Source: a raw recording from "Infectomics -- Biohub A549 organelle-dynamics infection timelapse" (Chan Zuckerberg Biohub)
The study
Live A549 human lung adenocarcinoma cells carrying fluorescent reporters are imaged in 3D over time on Mantis, a combined label-free and light-sheet microscope. With this marker the archive holds 45 fields with dengue virus at MOI 5 (five wells) and 9 uninfected control fields (one well). Fields of one well can overlap, so they are not independent replicates.

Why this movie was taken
It is one of many recordings collected to follow organelles during infection; it was not chosen for what it shows and may be uneventful. Dengue virus, MOI 5. Left: fluorescence, green = SEC61B (endoplasmic reticulum), magenta = pAL40 (viral infection reporter). From general knowledge, not the record, flavivirus sensors of this kind are anchored in the endoplasmic reticulum and move into the nucleus once cut by the viral protease. Right: label-free phase of the same field, one plane. 67 frames, 30 min apart, stated as 3 to 36 h after infection (taking the archive's 'hours post perturbation' as the first frame); 0.227 µm per pixel. Fluorescence is a projection that may not span the whole cell depth, reduced in size, gamma 0.7, fixed contrast; the brightest parts can saturate. Bleaching, drift and focus are uncorrected.

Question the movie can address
Do the reporter's location and brightness, the endoplasmic reticulum and the cells' shape and number change over the recording, and if so when and in which cells?

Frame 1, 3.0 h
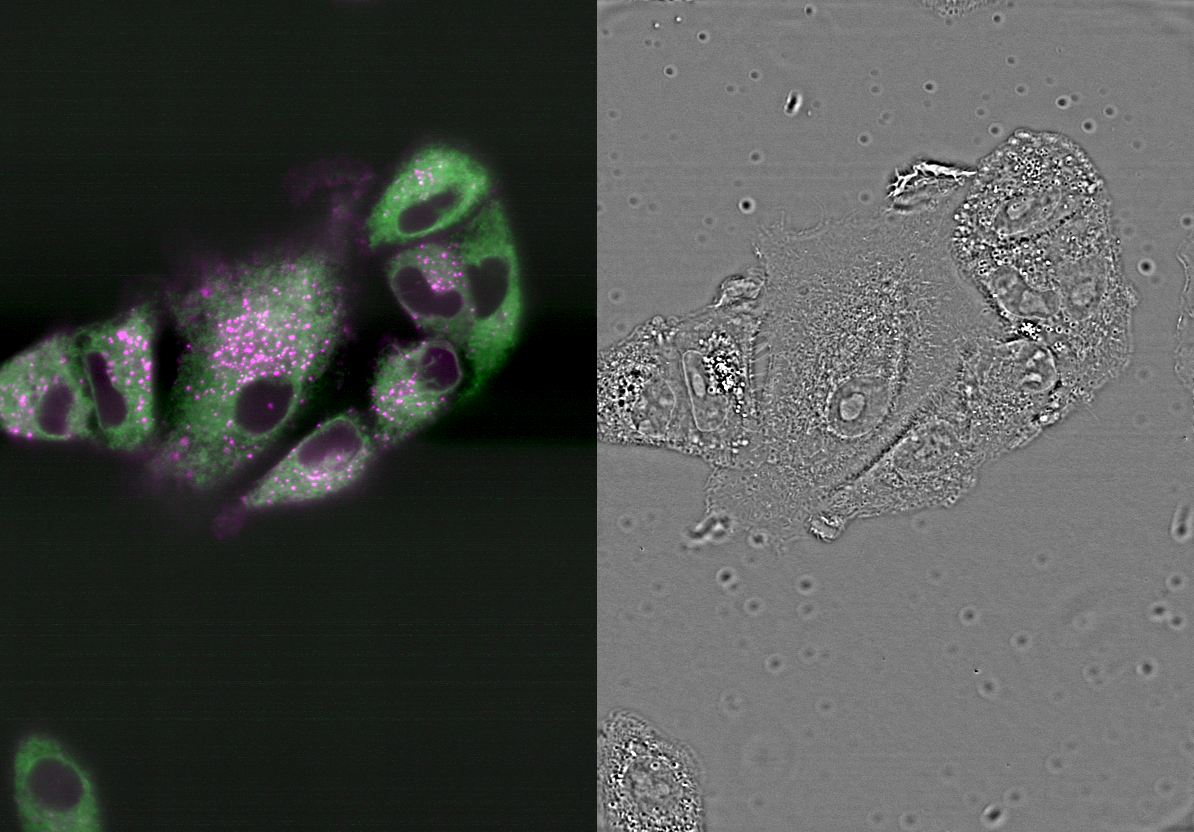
These A549 cells are lung epithelial cells whose endoplasmic reticulum (ER), marked by the translocon subunit SEC61B, makes membrane and secretory proteins and is continuous with the nuclear envelope. Dengue depends on this organelle: in other work, its RNA is translated there into a polyprotein, cut partly by the viral NS2B-NS3 protease, and replicated in remodelled ER membrane. If pAL40 works like similar sensors, protease activity should free it to enter the nucleus, so nuclear filling would report viral translation in that cell rather than entry.

At 3 h no cell shows that response. In an island of about eight cells and a separate neighbour, SEC61B fills the cytoplasm and rims the nuclei without obvious clumping, while the nuclei hold only faint pAL40 signal. Much of the reporter sits in cytoplasmic puncta, densest beside the nucleus of the very large, flat cell and sparse in some neighbours. These may be reporter aggregates or endolysosomes; they cannot be read as virus. The single spot over the large cell's nucleus may lie above or below it in projection. Cells already differ in marker levels, so each must serve as its own baseline. All are spread and attached, with nucleoli visible in several; the refractile granules in some are probably lipid droplets or vesicles.

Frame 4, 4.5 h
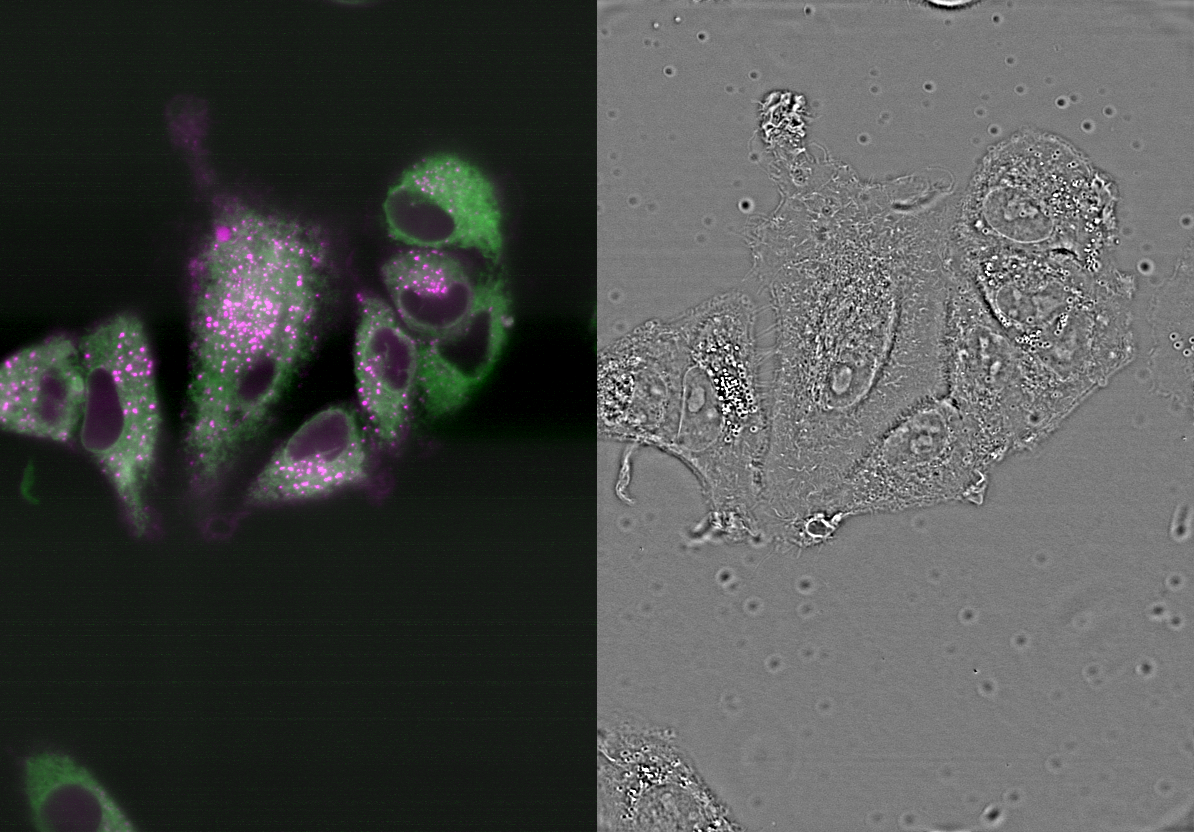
The cells are still moving actively, with no sign that the viral protease has acted on the reporter. In every cell the nucleus stays as faint in pAL40 as at 3 h, so no nuclear entry is detectable by 4.5 h. That fits early infection, but does not show which cells carry virus.

The large cell moves its ruffling edge: one ruffle is gone by 3.5 h, another rises at a different corner by 4 h, and by 4.5 h it tops a long protrusion, probably actin-driven. Its ER domain narrows while thin lamella remains spread around it. Faint pAL40 but no evident SEC61B enters the protrusion, so some reporter may lie outside the ER, perhaps at the plasma membrane or in cytosol. A larger pAL40 body at its base may be endocytic. The spot over the nucleus disappears by 4.5 h, consistent with a mobile overlying punctum.

Neighbours elongate or reposition their nuclei. SEC61B-lined folds cross one nucleus, already present at 3 h. All eight island cells remain attached.

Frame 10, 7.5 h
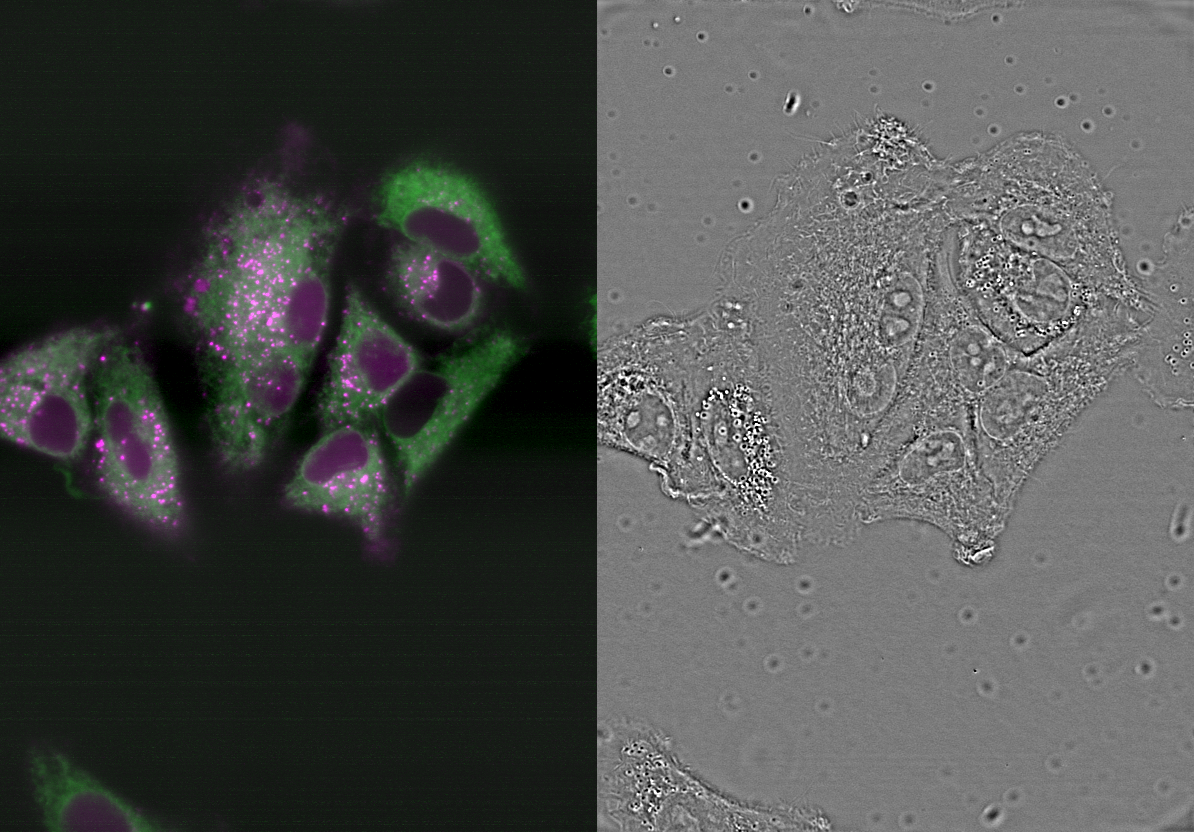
The first possible reporter response appears: from about 6 h nuclear pAL40 climbs modestly in the lower of the two smaller cells beside the large one and, equally, in the droplet-rich cell on its other side. The upper smaller cell had brightened by 5.5 h and then holds level. By 7.5 h these nuclei reach about 0.9 of their cytoplasmic signal, from 0.4 or less at 3 h, while the SEC61B-rich cells next to them barely change. Uninfected cells in the control fields stay at about half and at most 0.8, so early protease cleavage is likely, but the excess is small, cytoplasmic haze can contribute and puncta persist, so I would not call these cells infected yet.

The large cell is probably binucleate, correcting my earlier reading of one nucleus. By 7.5 h two nuclei with nucleoli are distinct, with no rounding or mitosis beforehand, so the second was probably hidden beneath ER and puncta. Its nuclear pAL40 also looks brighter, but uncovering the nuclei could account for part of that.

The same cell repeatedly builds and withdraws ruffle-tipped protrusions at different corners, while its neighbours reshape and rearrange. All eight island cells stay attached, with no obvious ER clumping.

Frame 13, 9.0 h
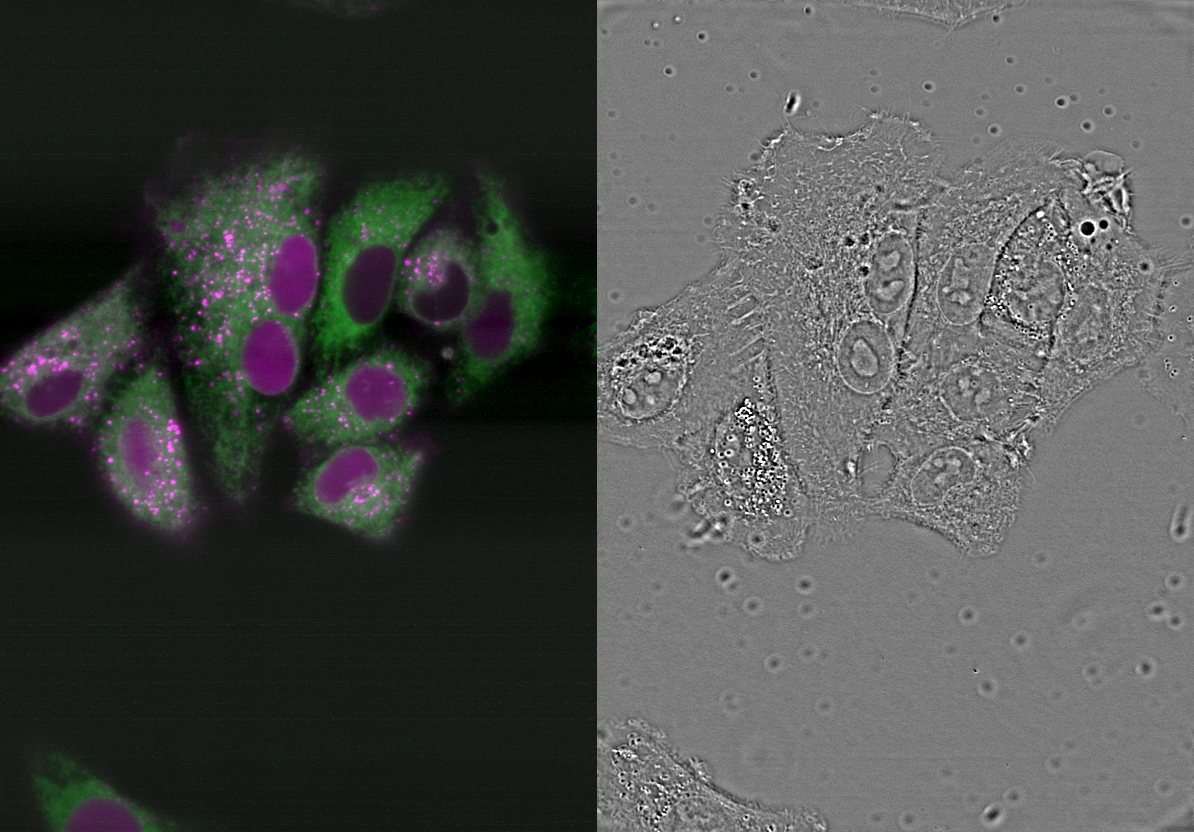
Viral protease is now probably releasing the reporter in most of the strongly labelled cells. Between 8.5 and 9 h pAL40 becomes brighter in the nucleus than in the surrounding cytoplasm in both smaller cells, the droplet-rich cell and the binucleate cell, and by 9 h their nuclei are similarly bright. Uninfected control nuclei never outshine their cytoplasm, so rising expression or basal cleavage is a poor explanation. The binucleate cell's two nuclei gain pAL40 together, as expected if freed reporter spreads through one shared cytoplasm, and the rise continues after 8 h, when both are already clear of overlying puncta. The rightmost SEC61B-rich cell begins to rise by 9 h. The granular cell and the other SEC61B-rich cell stay dim, which argues against a field-wide focus change. Puncta persist but scatter in the large cell, so they need not be the source of the nuclear reporter.

ER texture shows no clear disruption, and all eight cells remain attached and motile. The upper SEC61B-rich cell slides around the granular cell toward the large one, while the rightmost cell moves up the opposite side. Where the rightmost cell ruffled at 8.5 h, SEC61B-excluding vacuoles appear by 9 h, probably macropinosomes.

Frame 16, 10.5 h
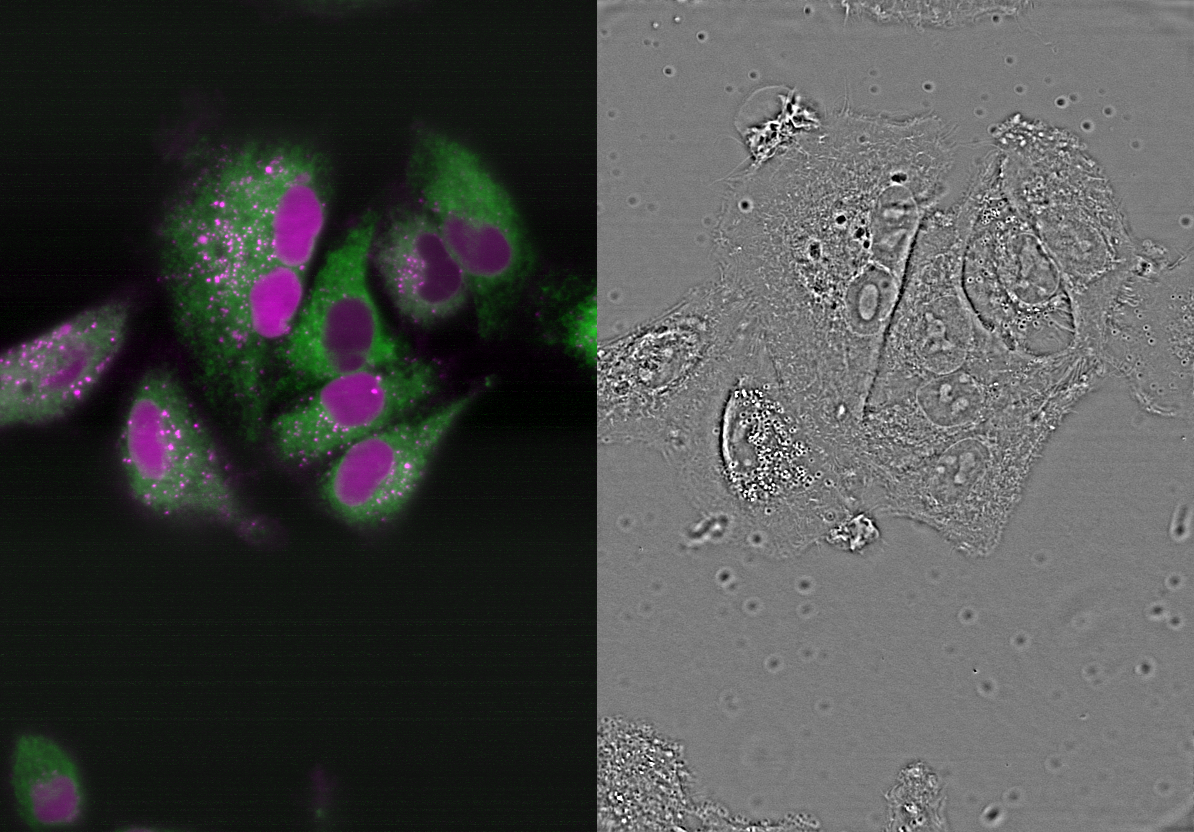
Reporter is still building up in nuclei, and the response has spread. The binucleate cell is now furthest along, with both nuclei brightening together, and the droplet-rich cell below it follows closely, ahead of the two smaller neighbours. The binucleate nuclei also look smaller by 10.5 h, so compaction may add to the signal. Both SEC61B-rich cells join weakly and in step: the upper one as well as the rightmost more than doubles its nuclear pAL40 between 9 and 10.5 h and now clearly exceeds its cytoplasm. The granular cell stays dim, and the left-edge nucleus only draws level with its cytoplasm despite many puncta, so cytoplasmic reporter load alone does not set nuclear signal. Staggered protease activity explains this best, since uninfected controls show no such shift; differences in reporter expression may still set how bright each nucleus becomes.

SEC61B shows no obvious collapse or clumping. The binucleate cell's ruffles shift between corners, and large, dim pAL40 bodies appear near its edge at 10 h, then fade from view, perhaps macropinosomes. The upper SEC61B-rich cell wedges down toward the smaller neighbours, while the rightmost cell presses against or over the granular cell. All eight remain attached.

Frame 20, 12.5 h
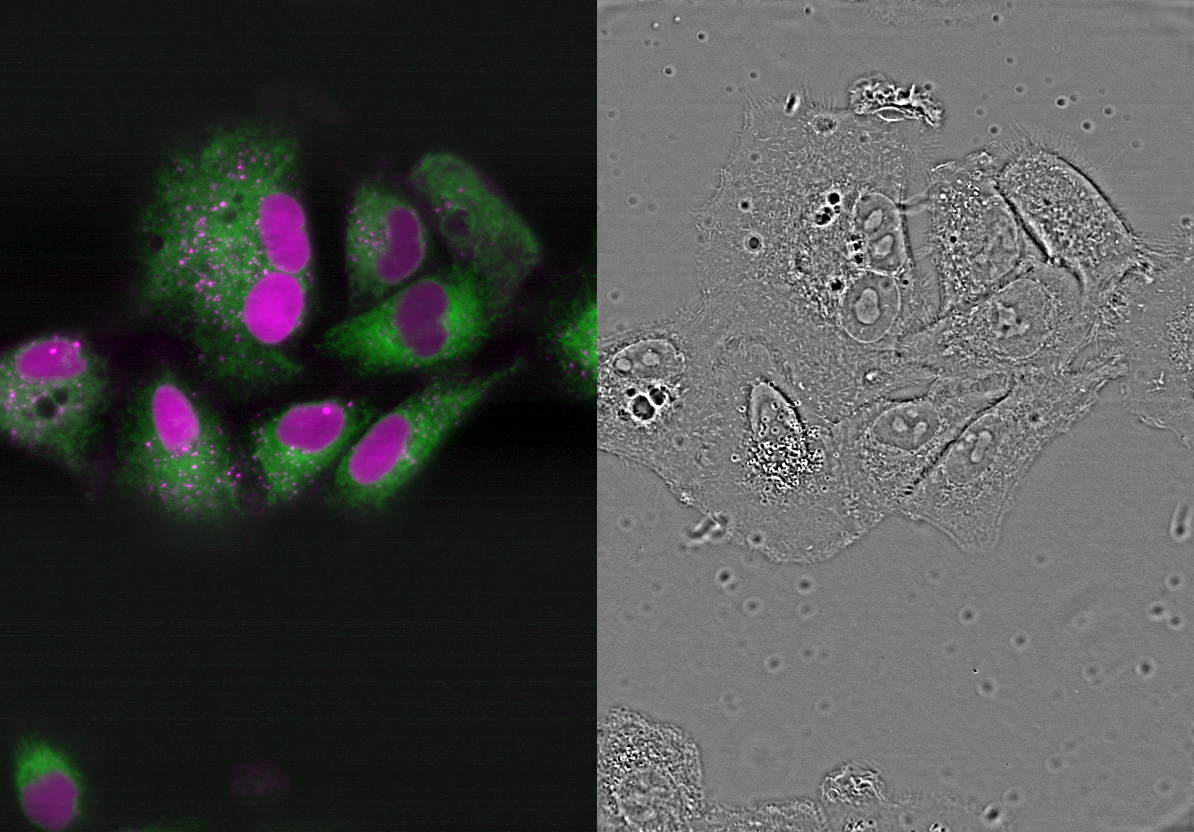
The rightmost cell probably enters mitosis between 12 and 12.5 h. Its nuclear pAL40 builds until 12 h, then disappears in one step, leaving diffuse cytoplasmic signal and a reporter-poor central zone. It also draws in its edges, leaving what look like retraction fibres, and its nuclear outline disappears in phase. Nuclear-envelope breakdown would spill freed reporter and explain all this; rupture or changed depth remain possible until it divides or its nucleus returns.

Reporter accumulation now extends to the left-edge cell, whose nucleus brightens from about 11.5 h as SEC61B-excluding vacuoles become prominent nearby. The binucleate cell stays brightest, its lower nucleus still below the display ceiling, while the droplet-rich cell keeps rising. The granular cell is the last to respond: its nucleus passes its cytoplasm at about 12 h. It and the upper SEC61B-rich cell reach only about a third of the brightest nuclei, close to the rightmost cell's level before its mitosis. All eight original cells thus now show the nuclear shift that uninfected controls lack, so staggered protease activity is the best reading.

In the binucleate cell, round ER-free holes appear beside the ruffle at 11 h, one next to a pAL40 body, supporting macropinocytosis. Its ER otherwise stays dispersed, and no island cell has detached.

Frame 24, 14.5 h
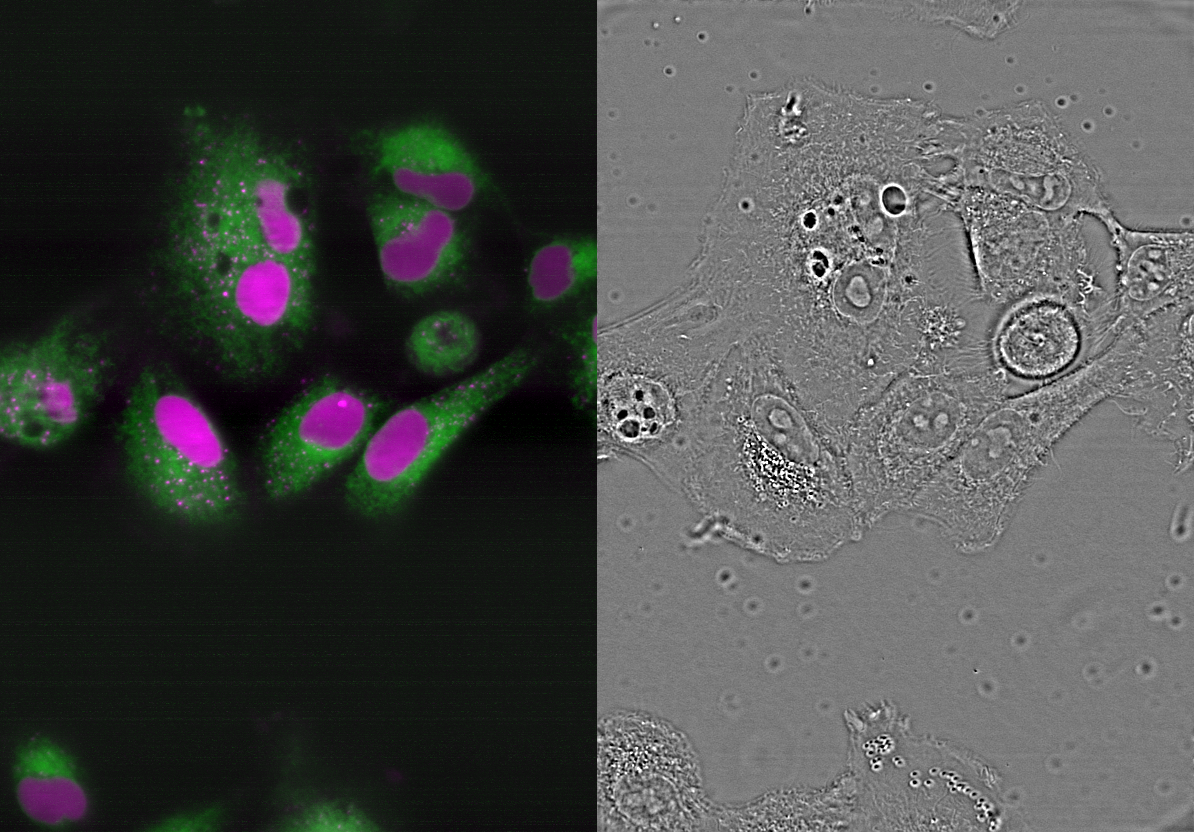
The rightmost cell does divide, confirming mitosis. It becomes two small rounded bodies by 13 h, and by 13.5 h two spreading daughters with re-formed nuclei separate around the SEC61B-rich cell. Both nuclei regain pAL40 within half an hour, at about their mother's level, and rise only slightly by 14.5 h. This fits released reporter spilling out at envelope breakdown and being re-imported, so the daughters' early signal may be largely inherited and need not mean new cleavage. Their mother's reporter response, which makes infection probable, did not block division.

The SEC61B-rich cell between them probably follows: its nucleus is intact at 14 h, but by 14.5 h the cell is round, without nuclear pAL40, and SEC61B surrounds a dark centre, probably condensed chromosomes.

In the binucleate and left-edge cells, ER-free vacuoles enlarge or multiply and appear to press on or overlie the nuclei. The binucleate cell's upper nucleus narrows and dims unevenly by 14.5 h, and the left-edge nucleus becomes irregular, so lower signal there probably reflects deformation or masking rather than reversed cleavage. The droplet-rich nucleus stays very bright, and the granular cell's nucleus gains about half again in two hours.

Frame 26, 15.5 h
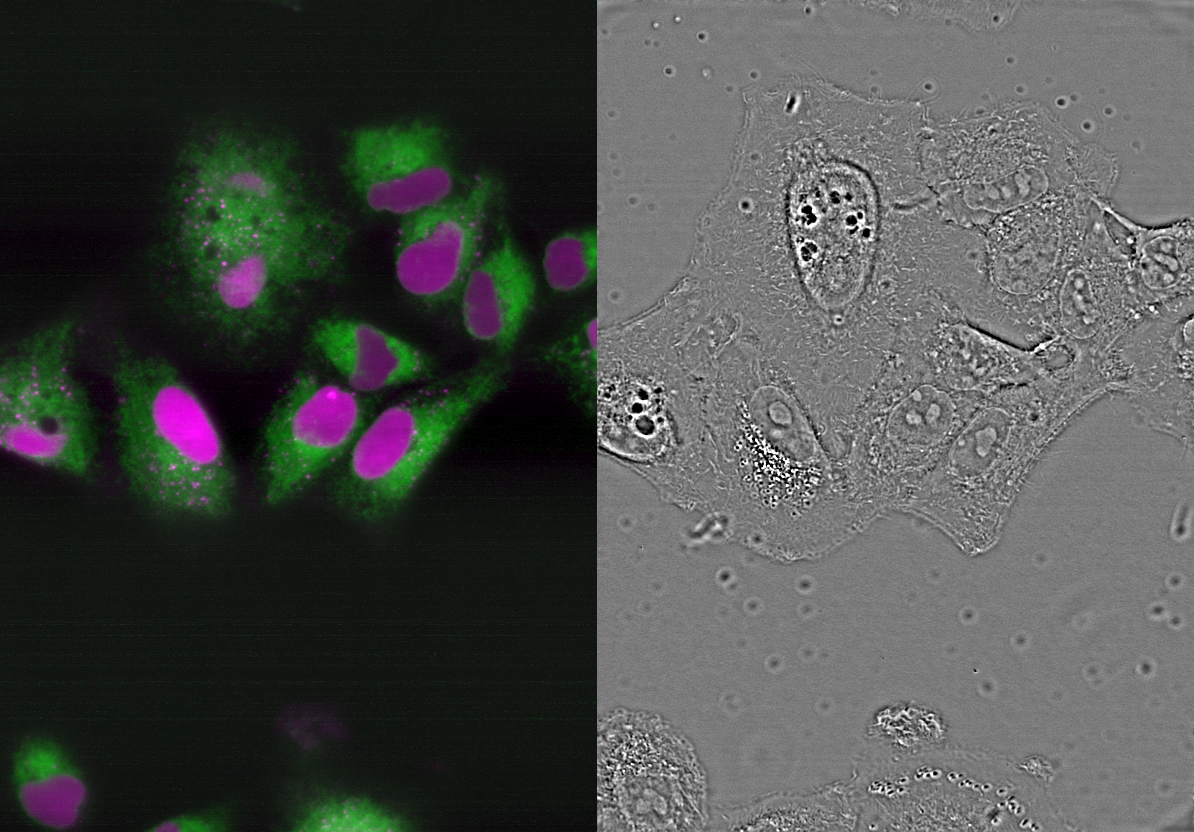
The second division is now confirmed: the rounded SEC61B-rich cell has split by 15 h, and by 15.5 h its two daughters are spreading and moving apart. SEC61B already borders re-formed nuclei at 15 h, and both contain pAL40 at about their mother's pre-division level, less than the smaller neighbours. Re-import of her nuclear pool would explain this; half an hour is too short to show whether new cleavage adds to it.

The binucleate cell reorganises most. Its centre gathers into a thick, sharply bounded dome holding several vacuoles, while thin lamella stays spread around it. From 14.5 to 15.5 h its upper nucleus loses about half of its pAL40 and its lower nucleus about a quarter, and SEC61B haze spreads over them. The droplet-rich nucleus stays bright, so general bleaching or a field-wide focus shift is unlikely. Nuclei displaced in depth or covered by ER probably account for much of the loss; leakage through a damaged envelope remains possible, although cytoplasmic pAL40 does not clearly rise. This could be early stress, but the cell remains attached.

In the left-edge cell, an enlarged vacuole lies against the nucleus, which is now flattened but still bright.

